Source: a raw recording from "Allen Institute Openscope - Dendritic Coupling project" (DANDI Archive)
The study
Awake, head-fixed mice, free to run on a wheel, watch Gabor-patch sequences and natural movies while two depths of a visual area are imaged together. It asks whether coupling between apical dendrites and cell bodies depends on how well visual input matches predictions.

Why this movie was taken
It is one of many recordings, not chosen for what it shows; here movies play only in the habitual forward direction. Female, 157 days old, Rbp4-Cre;Camk2a-tTA;Ai93, anteromedial visual area. Layer 5 pyramidal neurons express GCaMP6f, brighter when calcium rises. Left panel: nominal 15 µm, aimed at apical dendrites; right: nominal 375 µm, aimed at cell bodies. Bright cells may ghost between panels. 160 frames, about 0.28 s apart, 0 to 44.41 s, each averaging three raw frames (10.7 Hz). Movies: 'Touch of Evil' 0.7-9.7 and 10.7-19.8 s, 'worms' 20.8-29.8 s, 'flower' 30.8-39.8 and from 40.8 s, with 1 s blanks between. Wheel speed is 0 until about 31 s, then climbs to over 40 cm/s. Already motion-corrected and denoised; contrast is fixed, narrow and separate per panel, so brightness cannot be compared between panels. Panels are trimmed and shrunk; scale not recorded. The record does not explain the horizontal bands.

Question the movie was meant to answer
Does fluorescence at each depth change with the movies, blanks or running, and are changes at the two depths related?

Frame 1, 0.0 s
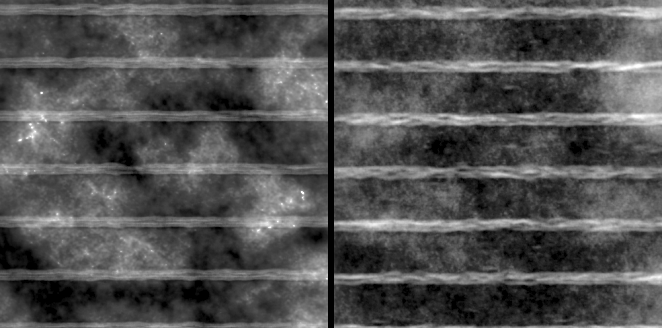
Layer 5 pyramidal neurons in this higher visual area span the cortex: cell bodies and basal dendrites sit deep, and an apical dendrite climbs to a branching tuft near the surface. In other work, the deep compartments receive much feedforward and local input, while tufts gather feedback and other long-range input (PMC10192216). Tuft calcium spikes can promote burst firing at the soma, and somatic spikes can travel back into the tuft. GCaMP6f reports the resulting calcium, so the recording probes whether familiar forward-played movies, their blanks or running shift the two depths together or separately.

The mouse is now still, just before the first movie. Near the surface, small groups of bright beads and short, thin segments lie within a mottled haze, as expected of tuft branches and spines, or boutons of layer 5 axons, crossing the plane among blurred neuropil; dark patches are probably vessel shadows or weakly labelled tissue. The deep plane shows no outlined somata. Most of its faint mottling repeats the superficial pattern in the same places, so much of it is probably ghosting, perhaps with shadows of surface vessels, rather than deep neuropil. Only the bright haze at one edge is clearly stronger than such a copy would be. Similar brightness changes in the two panels could therefore mimic coupling. The straight bands crossing both depths do not follow cell anatomy. One frame cannot separate active calcium from resting brightness.

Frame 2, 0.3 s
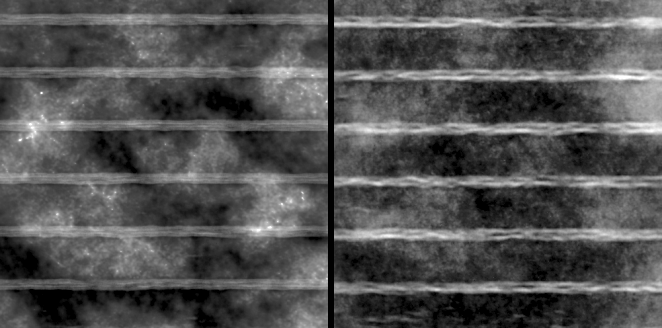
Neither depth shows a clear calcium event in this interval: the mouse is still, the first movie has not begun, and the layer 5 network looks much as it did. Near the surface, the same groups of bright beads and short branches keep their places and roughly their brightness, and the deep plane is still diffuse, with no cell body standing out. The bands have moved across both planes while the dendrites stayed put, which supports the earlier view that they are not tissue. Local brightening where a band now crosses a tuft cluster therefore should not be read as calcium entry.

In other work, GCaMP6f signals from single spikes fade over a few hundred milliseconds. Beads that stay bright for 0.28 s could thus be strongly labelled spines and branches at resting calcium, or dendrites with continuing activity; two frames cannot separate these. The interval gives a short pre-movie baseline, but no evidence yet about coupling between tufts and cell bodies.

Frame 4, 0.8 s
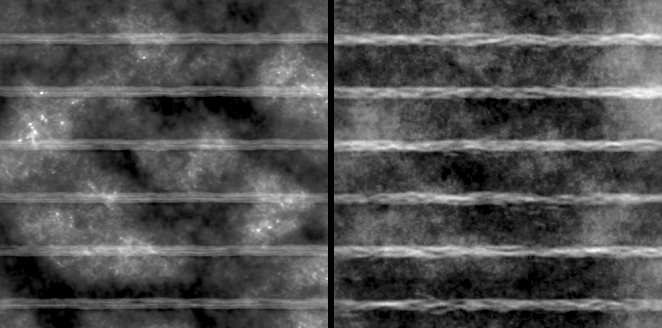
The layer 5 network shows no clear calcium response as the still mouse's first movie begins. This is expected so early: the movie has run for only about 0.1 s, and in other work visual signals take several tens of milliseconds to reach higher visual areas, then GCaMP6f needs tens of milliseconds more to brighten. Silence here therefore does not mean the neurons ignore the movie.

Near the surface, the same tuft clusters keep their beads and short branches. One isolated bead looks slightly brighter, perhaps from calcium in a single spine or branch, but a small focus shift or a passing band could do the same. Its neighbours do not brighten with it, so there is no sign of a spreading tuft spike. The deep plane remains diffuse, with no cell body standing out. Beads that have now stayed bright for 0.8 s fit strong labelling or sustained calcium better than isolated single spikes.

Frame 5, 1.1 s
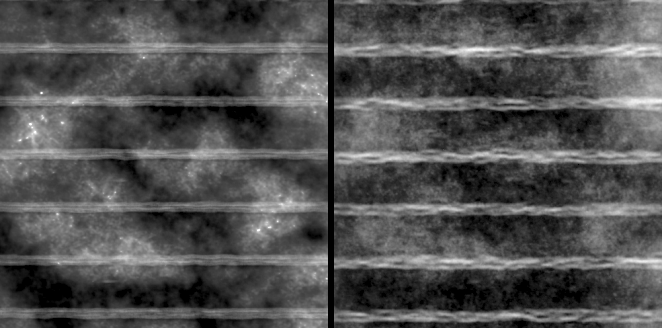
The layer 5 network still shows no clear calcium response, and this silence says more than the last, because the first movie has now run for about 0.4 s. That is long enough for visual input to arrive and for GCaMP6f to brighten, so a strong, synchronous onset response across the labelled cells should be starting to show. Instead, the tuft clusters keep the same beads and short branches, without a wave of brightening along any branch, and the deep plane stays diffuse, its largest changes following the moving bands.

In other work, natural scenes drive small, varied subsets of pyramidal cells, and familiarity can weaken responses. Probably any activity here is sparse, or lost in blurred neuropil; a still animal's lower arousal could also contribute. The isolated bead that seemed brighter shows no further rise, weakening the idea of a local dendritic event. With no event at either depth, coupling remains untested.

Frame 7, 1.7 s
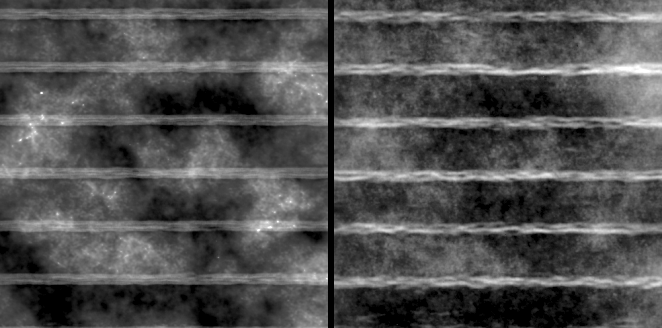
The layer 5 network still shows no clear calcium event, although the first movie has now played for about one second to the still mouse. That extends the earlier result beyond a brief onset response: neither a delayed rise nor a sustained one shared by many labelled cells has appeared. The tuft clusters keep the same beads and short branches, with no branch filling in between its beads, as a calcium spike spreading through the tuft probably would. One small bead near the surface looks fainter, but a band has just passed it, so this need not be falling calcium.

The deep plane's soft patches change no more than the bands and frame-to-frame noise, and still no cell body emerges. Persistent beads alongside a quiet deep plane are not evidence of uncoupling: the beads may simply be strongly labelled, and the deep cells may be poorly resolved or belong to other tufts.

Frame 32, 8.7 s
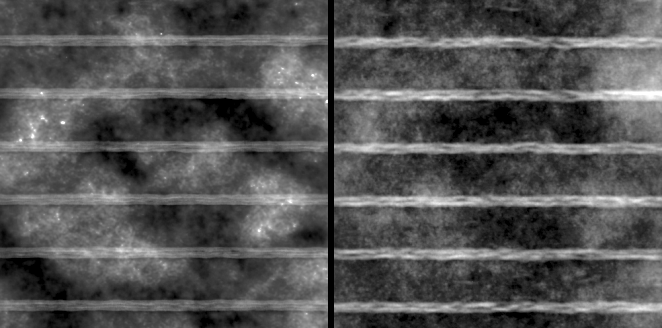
The layer 5 network shows no large, shared calcium change after about eight seconds of the first movie, with the mouse still at rest. The superficial signal as a whole sinks slightly until about 3 s and recovers by about 8 s. The recovery is somewhat larger in bright tissue, but dark areas take part too, so scattered light or slow optical change could explain it as well as weak activity in many fine processes. The deep plane remains diffuse with no cell body emerging. This argues against strong recruitment of many labelled cells by the film.

Within the tufts, activity, if any, is local. In one cluster an isolated bead brightens over the first few seconds to roughly one and a half times its earlier contrast and then holds, while neighbouring beads stay much as they were and a thin branch elsewhere grows less distinct. Calcium in a single spine, bouton or short branch could do this; so could a focus shift of a micrometre or so. Other beads have lasted throughout, which makes strong labelling or resting calcium more likely for them than isolated spikes. No deep cell changes with the bead, so coupling remains untested.

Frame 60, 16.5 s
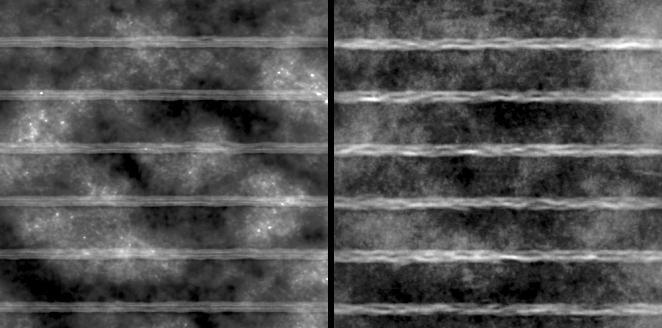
The layer 5 network has passed through a blank and returned to the same film, now nearly six seconds into its second showing, without a shared calcium change at either depth. The mouse is still at rest. Mean signal does not step when the film ends, nor when it restarts a second later, beyond its ordinary drift, so neither a blank response nor a restart response spread across the labelled cells is apparent. The tuft clusters keep their overall pattern, and the deep plane remains diffuse, with no cell body emerging. Sparse responses, or adaptation between showings, cannot be judged from this.

Within one tuft cluster, the compact bead that stood out at 8.7 s stays bright through the blank and early second showing, then fades by about 15 s; a smaller neighbour brightens around the blank and later dims. Several nearby beads stay bright. This patchy rise and fall could be calcium in one or two spines, boutons or short branches, but a slight focus shift could do the same. It does not resemble a calcium spike shared across a tuft, and no deep cell changes with it, so coupling remains untested.

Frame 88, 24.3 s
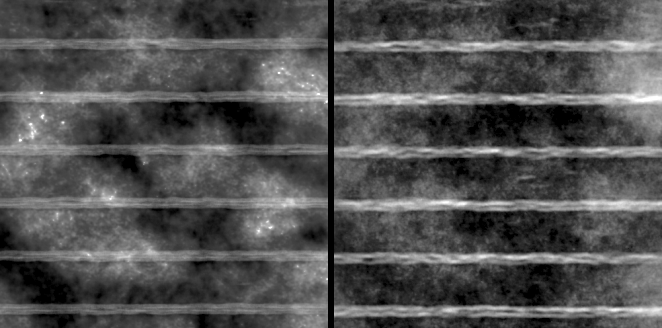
Part of one layer 5 tuft cluster has probably been active: several beads and a short segment brightened together around the start of a new film, 'worms', while the mouse was still. They began to rise at about 20-21 s, around the blank and film onset, peaked at about 22-24 s and are now dimming. A bead in another cluster rose at about the same time. Beads that rise and fall together along one stretch fit calcium in a dendritic branch or an axon better than scattered flicker from passing bands. The match to the film is a single occurrence, so visual drive is only a guess, and a small focus shift cannot be excluded.

Most other labelled structures did not join in. Mean signal shows no clear step at the end of 'Touch of Evil', and at the start of 'worms' both depths only drift slightly downward, within their usual range, so no widespread response to the blank or the new film is apparent. The deep plane stays diffuse and no cell body emerges. The local event therefore has no visible somatic partner, and coupling remains untested.

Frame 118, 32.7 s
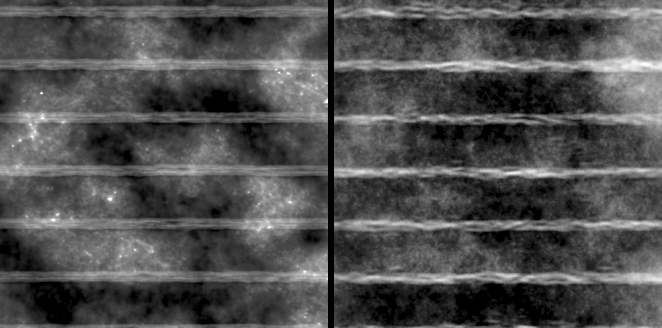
The layer 5 network has met two changes almost together, the start of the 'flower' film and the mouse beginning to run, and small superficial structures have become more active-looking without a sustained calcium rise shared across the labelled cells. In other work, running raises calcium signals in layer 5 tufts of primary visual cortex (PMC6974354), so a general rise was possible; mean signal at either depth shows none that lasts.

The local changes are strong. One bead brightens to about six times its earlier contrast, and a second and third rise several-fold in other clusters. These three began at about 28-30 s, before 'flower' and running, so neither can have started them; another bright spot appeared near the surface at about 31.6 s, just after running began. One tuft cluster now shows a beaded, more continuous branch, and fine segments appear in another. Calcium in individual spines, boutons or short branches is a reasonable reading. A small focus shift is the main alternative, because running can move the brain by several micrometres in depth and make boutons brighten or dim (PMC7318612), and the bands in the deep plane split at about 31.6 s as though tissue moved between averaged frames. The deep plane shows no distinct somata, leaving coupling untested.

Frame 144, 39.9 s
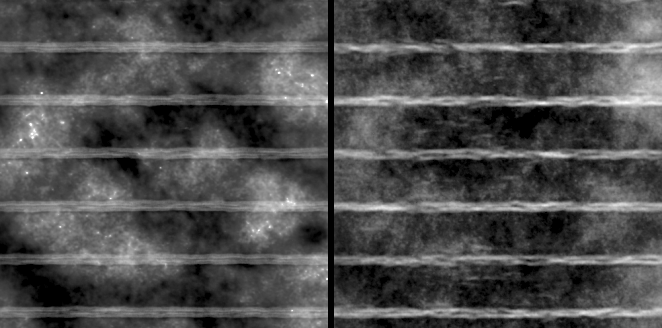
Small superficial structures of the layer 5 network have kept switching on and off during about nine seconds of running and 'flower', while no calcium rise is shared across the labelled cells at either depth. At least four beads or short segments brightened strongly and peaked at different times between about 36 and 39 s. The bead that was bright when running began stayed bright for most of the film and faded by about 39 s. Mean signal at both depths is, if anything, slightly below its resting level. 'Flower' has just ended, and the blank is only about 0.1 s old, too early to judge a response to it.

The staggered timing does not look like one calcium spike filling a tuft. It fits separate spines, boutons or branches active for seconds at a time, perhaps driven by running, the film or both. A single abrupt focus shift would have changed many structures at once; here persistent beads keep much of their brightness and the fine surrounding texture keeps its pattern and place. A smaller or fluctuating shift in depth remains possible, since running moves the brain. The deep plane still lacks distinct somata, leaving coupling untested.

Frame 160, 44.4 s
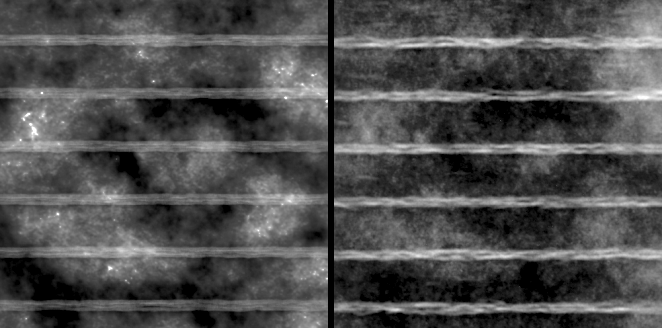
The layer 5 tufts now show the strongest local changes of the recording, about 3.6 s into the repeat of 'flower' with the mouse still running. In one cluster a short, thick, bright branch appeared at about 40.5-41 s, around the end of the blank and the film's return, and has stayed bright. A compact spot elsewhere rose over about the same seconds to several times its earlier contrast, a bead in another area brightened more slowly, and two others flared for about a second or two. Mean signal shows no clear step when the film returns, so these are local events, not a response shared across the labelled cells.

Sustained calcium in a few branches, spines or boutons, driven by the film or by running, is a good candidate. The texture around the new branch is nearly unchanged while the branch brightens about five-fold, which argues against a large focus shift; a small one remains possible while the animal runs.

At depth, no cell body emerges. The deep plane brightens faintly beneath the thick branch, by about a quarter of the superficial change, which matches the general ghosting between panels and so is not evidence of coupling. Coupling remains untested rather than absent.

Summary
Layer 5 pyramidal neurons receive feedback and other long-range input in their superficial tufts and much feedforward and local input nearer the cell body. In other work, tuft calcium spikes and back-travelling somatic spikes link these compartments. Here, neither depth shows a strong calcium rise shared across the labelled cells: not when films start or stop, not during the blanks, and not when 'flower' and running began almost together.

Small superficial structures do change, and mostly late. Of the 25 strongest local rises, 6 peaked in the first 30 s at rest and 19 in the last 14 s, during 'flower' and mostly running. At rest, one bead brightened in the first few seconds and faded by about 15 s, and several beads in one cluster rose together around the start of 'worms' (22-24 s). Three beads began rising at about 28-30 s, before running; others followed at staggered times. A thick branch and a compact spot appeared at about 40.5-41.5 s and lasted to the end. Calcium in single spines, boutons or short branches is a good candidate, but running can also shift focus. The deep plane shows no somata; away from one bright edge it largely repeats the superficial pattern at about a quarter of its contrast, probably mostly by ghosting.

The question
The movie answers this only partly. At both depths, mean signal changes across film onsets, film ends and the four blanks are about as small as its ordinary drift, so no widespread response to films or blanks is apparent. Sparse responses cannot be ruled out. With running and 'flower' the mean does not rise lastingly at either depth, but strong local rises near the surface become several times more frequent. Running cannot be separated from 'flower', some rises began before both, and focus remains a confound. A large focus shift is unlikely, because the beads show no sideways displacement and the fine texture stays almost as similar to itself as it was at rest. Coupling is not answered: no soma is resolved, and the deep pattern is largely a copy. In two other recordings of this mouse, nominally 300-311 µm deep, individual cell bodies are visible and brighten, so their absence here probably reflects this recording's deep plane or signal rather than silent cells.

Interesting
1. Local superficial rises cluster after about 28 s and peak one after another. This could be staggered calcium in separate spines, boutons or branches as the animal becomes active, or small movements in depth. In another recording of this mouse, with reversed films included, superficial branches and deep cell bodies also brighten mainly around running bouts. I am confident of the clustering but not its cause. A calcium-independent red label in the same neurons, with brief z-stacks, would separate the two.

2. Several beads stay bright for many seconds while the animal is still. They could be strongly labelled spines, or boutons of layer 5 axons, with high resting calcium or continuing activity. Their persistence is clear; their identity is not. High-resolution tracing of sparsely labelled cells would identify them, and blocking local spiking would show how much of the signal depends on activity.

3. The edge of the dark gap between clusters, probably a vessel shadow, is blunter at 30-34 s, around running onset, than at 7-10 s or 42-45 s. Vessel dilation or a brief focus change could contribute, but the gap's darkness also drifts at rest. Confidence is low. A fluorescent plasma dye would show vessel diameter across running bouts.

